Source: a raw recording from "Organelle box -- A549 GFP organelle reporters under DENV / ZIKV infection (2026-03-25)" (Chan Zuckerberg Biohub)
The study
Live A549 human lung adenocarcinoma cells, each well carrying one GFP-tagged organelle marker, were imaged in 3D every 6 hours on a spinning-disk confocal, in two uninfected wells, a Dengue virus well and a Zika virus well.

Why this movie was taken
It is one of 9 Zika fields with this marker, all from one well; 9 Dengue and 18 uninfected fields allow comparison. The collection records organelles and cell shape over time with and without virus; this field was not chosen for what it shows. Left panel: GFP-tagged NPM1, a nucleolus marker, as a maximum projection that may not span the whole cell depth (gamma 0.7, fixed contrast; the brightest parts can saturate). Right panel: label-free phase of the same field, one plane, reconstructed from brightfield. Nothing reports which cells are infected. There are only 4 frames, at 0, 6, 12 and 18 h after the first; filming began a few hours after virus was added, dose not given. Scale 0.353 µm per pixel. Cells can move, divide or detach unseen between frames; bleaching, drift and focus are uncorrected. Fields of one well may overlap and are not independent replicates.

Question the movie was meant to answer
In a well given Zika virus, do the NPM1 signal, the cells' appearance or their number change over 18 h, and if so how?

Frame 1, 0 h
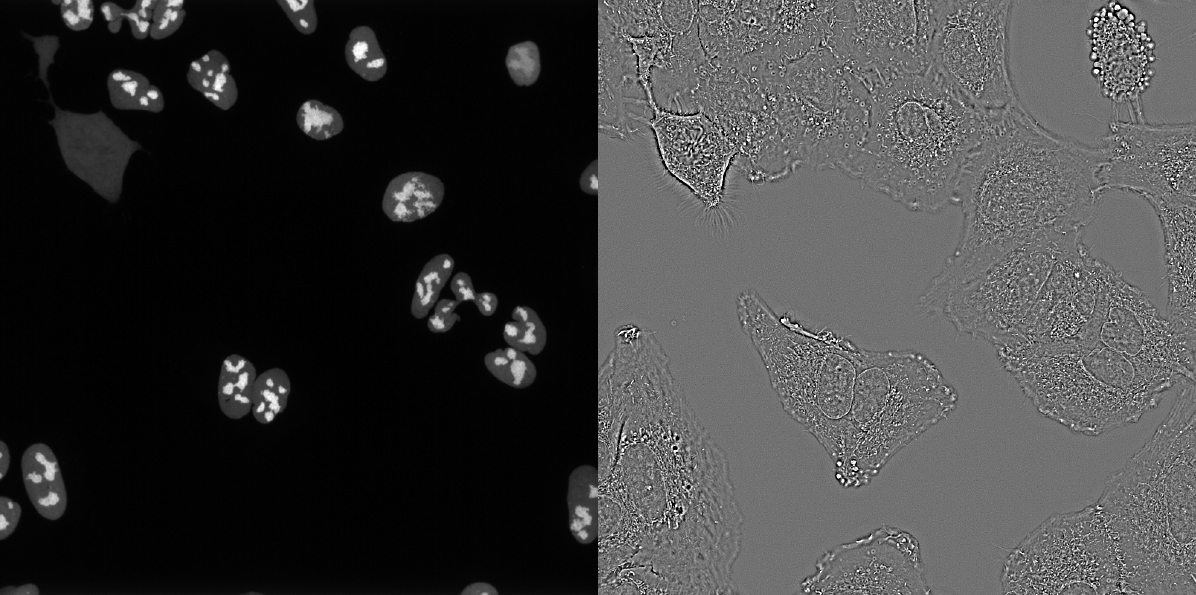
These A549 lung carcinoma cells carry GFP-tagged NPM1, an abundant protein that helps form the nucleolus's outer granular component, where ribosomal subunits are assembled. NPM1 exchanges constantly with the nucleoplasm, so its distribution reflects nucleolar organisation: in other work it disperses through the cell at mitosis and leaves nucleoli under some stresses. Zika virus replicates its RNA in the cytoplasm on ER membranes, but its capsid protein can enter nucleoli; in infected neural progenitors nucleolar NPM1 falls relative to nucleoplasm (PMC5709411). The experiment asks whether nucleoli, cell shape or cell number change over 18 h in a virus-treated well.

Now, a few hours after virus addition, most nuclei look actively organised for ribosome production, with several irregular, NPM1-rich nucleoli in a dimmer nucleoplasm. Most cells are flat and spread, in islands, with about a third of the substrate still open. One nucleus is drawn into lobes joined by narrow bridges, probably an earlier division error, as this tumour line is genetically unstable.

Two cells differ. A contracted, angular cell with retraction fibres is probably in early mitosis: NPM1 fills the whole body without nucleoli or a nuclear boundary, and short streaks that exclude it coincide with rod-like structures, as expected of condensed chromosomes. Uninfected wells contain such angular mitotic cells too. A rounded, blebbed cell has a small nucleus with raised nucleoplasmic NPM1 and a weakly contrasted nucleolus. It may be stressed or only loosely attached; similar beaded cells occur without virus, so death cannot be assumed.

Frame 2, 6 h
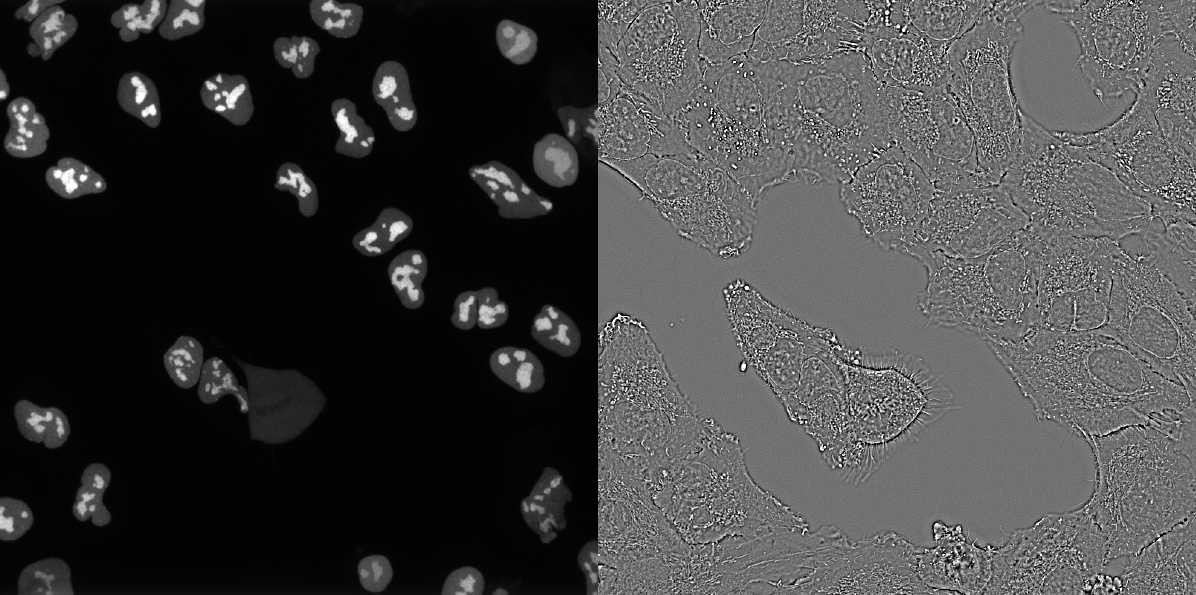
Cells are dividing and spreading, so the islands fill in: nuclei in view rise from roughly 23 to over 30 and open substrate shrinks from about a third to a fifth, although migration and drift may add to this. The early mitotic cell has gone. Where it stood lie two adjacent flat cells, both with well-formed, NPM1-rich nucleoli and nearly equal total NPM1, as expected if it divided and its daughters rebuilt their nucleoli within 6 h.

A new contracted cell with retraction fibres now forms part of the isolated island. NPM1 fills its body and is excluded from a narrow central band where rod-like chromosomes are gathered, so this cell is at or near metaphase. The island held two nuclei before and now holds two somewhat smaller ones plus this cell. Probably one cell divided while the other entered mitosis, though a cell arriving over the open substrate is possible. One of the two nuclei is drawn into a tail against the mitotic cell, perhaps squeezed by it.

Most other nuclei keep sharply bounded nucleoli. Nuclear outlines are modestly more indented, with more kidney, dumbbell and cleft shapes, perhaps because crowding and cytoskeletal forces indent the envelope; a virus effect is possible but not shown.

The blebbed cell is gone from the gap, and flat cells with similarly raised nucleoplasmic NPM1 now lie nearby, so it may have respread rather than died. Other blebbed cells appear at the lower edge.

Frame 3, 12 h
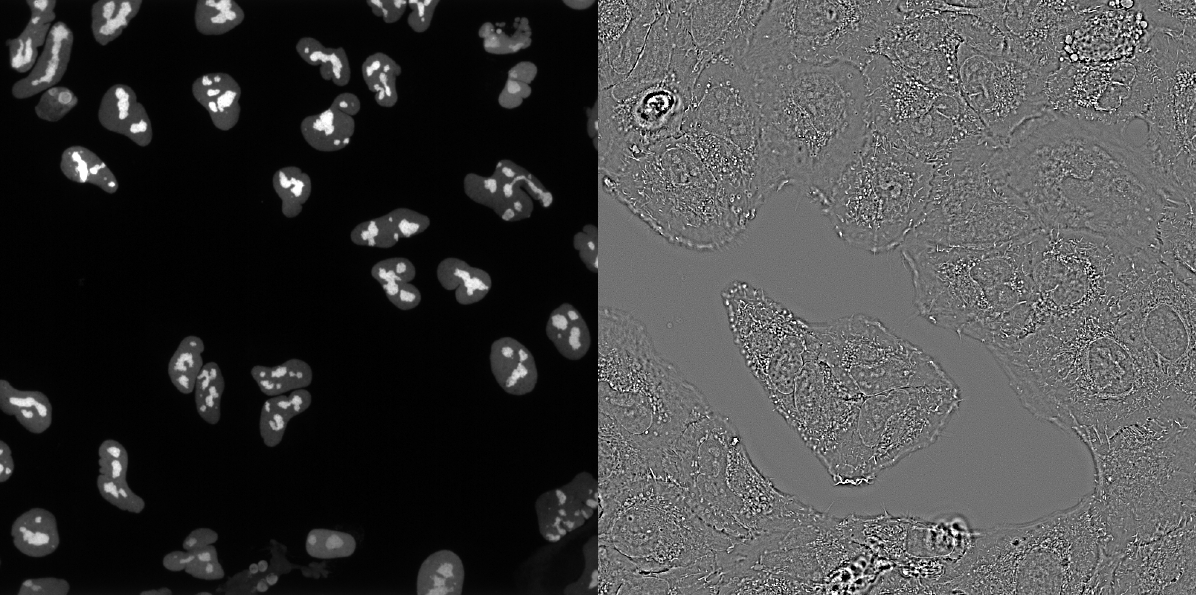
The metaphase cell in the isolated island has most probably completed division. In its place lie two flat neighbouring cells carrying similar amounts of NPM1, whose nuclei each hold several distinct nucleoli, as expected when NPM1 is released at mitotic entry and reassembles around active ribosomal genes afterward. Migration of two cells into the island is less likely, as open substrate still surrounds it. The neighbouring nucleus has lost its tail now that the mitotic cell no longer presses beside it, so that deformation was reversible and probably mechanical.

Most nuclei still keep compact, NPM1-rich nucleoli, though over half are now indented. The largest has folded deeply, drawing a nucleolus into a thin strand along one arm.

Some cells now look to be dying. The clearest lies at the lower edge, where several compact NPM1-rich bodies sit in a shrunken cell with dim, diffuse NPM1, as in nuclear fragmentation. A small rounded, refractile cell in the upper group has a ragged nucleus and is probably dying too. A third is packed with vesicles; its nucleus is scalloped, as if indented by them, with weakly contrasted nucleoli but nucleoplasmic NPM1 above that of most neighbours. It resembles the earlier blebbed cell, so its fate is open. Zika can kill A549 cells in other work, but background death is equally possible here.

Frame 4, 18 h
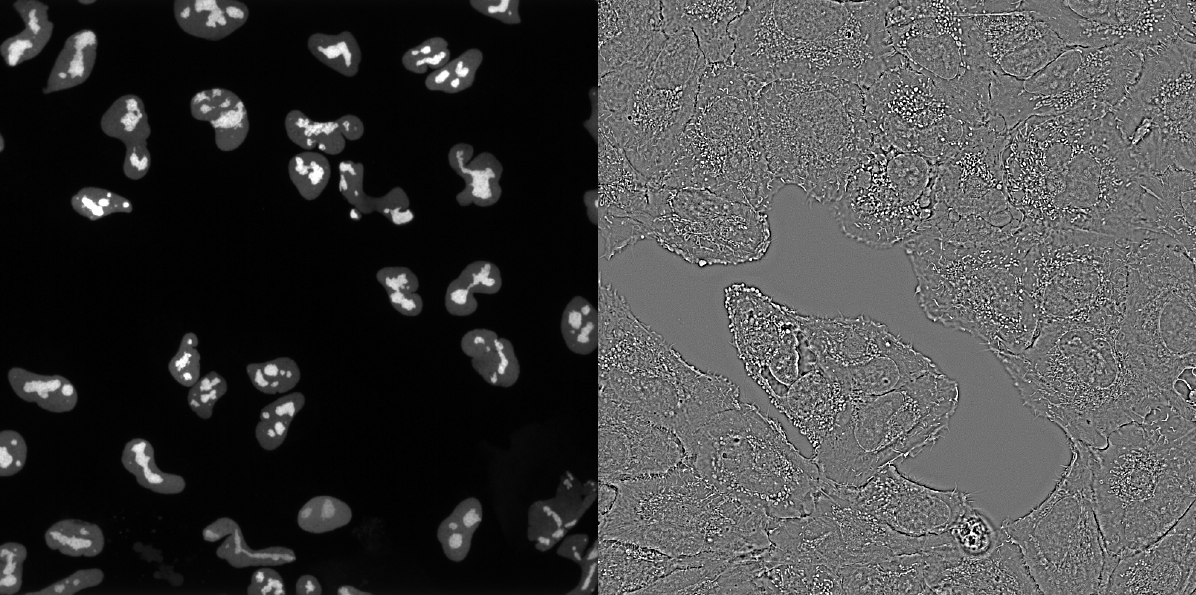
Nuclear deformation persists without a clear field-wide increase, and nucleoli hold together within it. Below the upper group, a nucleus that was probably the earlier spindle shape with two nucleoli is now two lobes on a thin, dim bridge, inside what looks like one cell. An NPM1-rich fragment beside it could be a micronucleus or a pinched-off lobe. In a neighbouring cleft nucleus, NPM1 forms two masses joined by a thread, consistent with a viscous nucleolus being stretched as the nucleus bends. Cytoskeletal forces in crowded, moving cells are a possible cause; uninfected wells also contain strongly lobed nuclei as they fill.

The island's four nuclei remain, supporting a completed division, and cells from the lower left have reached it, leaving only about a tenth of the substrate open. Nuclei stay in the mid-to-high thirties, so growth has levelled off or is offset by loss. The vesicle-packed cell is gone, having detached, respread or moved. Another cell now holds coarse vesicles around a nucleus with normal nucleoli. Zika induces vacuoles in neural progenitors in other work (PMC9555206), but one cell cannot establish that here.

NPM1 shows no field-wide dispersal. One cell at the gap's lower rim still has raised nucleoplasmic NPM1 and weak nucleoli, probably the same cell that looked so at 6 and 12 h, so this is a lasting state rather than a brief post-mitotic one.

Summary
NPM1 concentrates in nucleoli, where ribosomal subunits assemble, and exchanges with the nucleoplasm. At 0 h most nuclei hold several NPM1-rich nucleoli, in spread cells with about a third of the substrate open. Nuclei in view rise from about 23 to over 30 by 6 h and stay in the mid-to-high thirties from 12 h, while open substrate falls to about a tenth. Nuclear outlines become more indented up to 12 h, and at 18 h one nucleus is probably two lobes on a thin bridge. Nucleoli bend and stretch with their nuclei but mostly stay compact.

Two contracted cells with retraction fibres, one at 0 h and one at 6 h, are mitotic: NPM1 fills each cell and is excluded from condensed chromosomes. Each is replaced 6 h later by two flat cells with rebuilt nucleoli and similar NPM1 content, so division is the best explanation, though unseen. A few cells look rounded or fragmented at 12 h, when death probably offsets some growth.

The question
Partly answered. NPM1 shows no field-wide loss from nucleoli at any time: nucleolar contrast stays within the range of three uninfected fields. In infected neural progenitors, Zika cut nucleolar NPM1 relative to nucleoplasm by about 40% (PMC5709411); nothing that widespread appears here, though few cells may be infected. Whole-cell NPM1 marks mitosis, and fainter cytoplasmic NPM1 appears in a few other cells. Cell number rises, as it does in all three uninfected fields. Indented nuclei increase from roughly 30% to 40-60%, but one uninfected field also reaches nearly half at 18 h, another stays near 30%, and a Dengue field reaches more, so this is not specific to Zika. Vesicle-packed cells also occur without virus. No change can be assigned to Zika without an infection marker, and one well gives no replication.

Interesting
1. Nuclei become more lobed as the gaps fill. Crowding could explain this, since uninfected nuclei also lobe, but some lobed nuclei lie beside open substrate and uninfected fields vary. In dengue-infected cells vimentin forms a cage (PMC4546964), so a viral contribution is conceivable, with low confidence. Score nuclear shape blind against local density in all wells, then co-stain viral envelope protein, lamin, vimentin and tubulin.

2. Blebbed or vesicle-packed cells appear at 0 and 12 h with raised nucleoplasmic NPM1, and flat cells with similarly raised NPM1 lie nearby at 6 h. In an uninfected well, beaded cells at 6 h also give way to flat cells by 12 h. This may be a reversible retraction rather than death; identity across 6 h is uncertain. Image every 10 minutes with membrane and death reporters.

3. Some nuclei have raised nucleoplasmic NPM1 and weak nucleoli, and one probably keeps this from 6 to 18 h. That argues against brief early G1 reassembly. Similar nuclei are common in one uninfected well, so a stable subpopulation, perhaps with different reporter level or ribosome production, is more likely than Zika stress. Total NPM1 staining and nascent rRNA labelling would separate these.

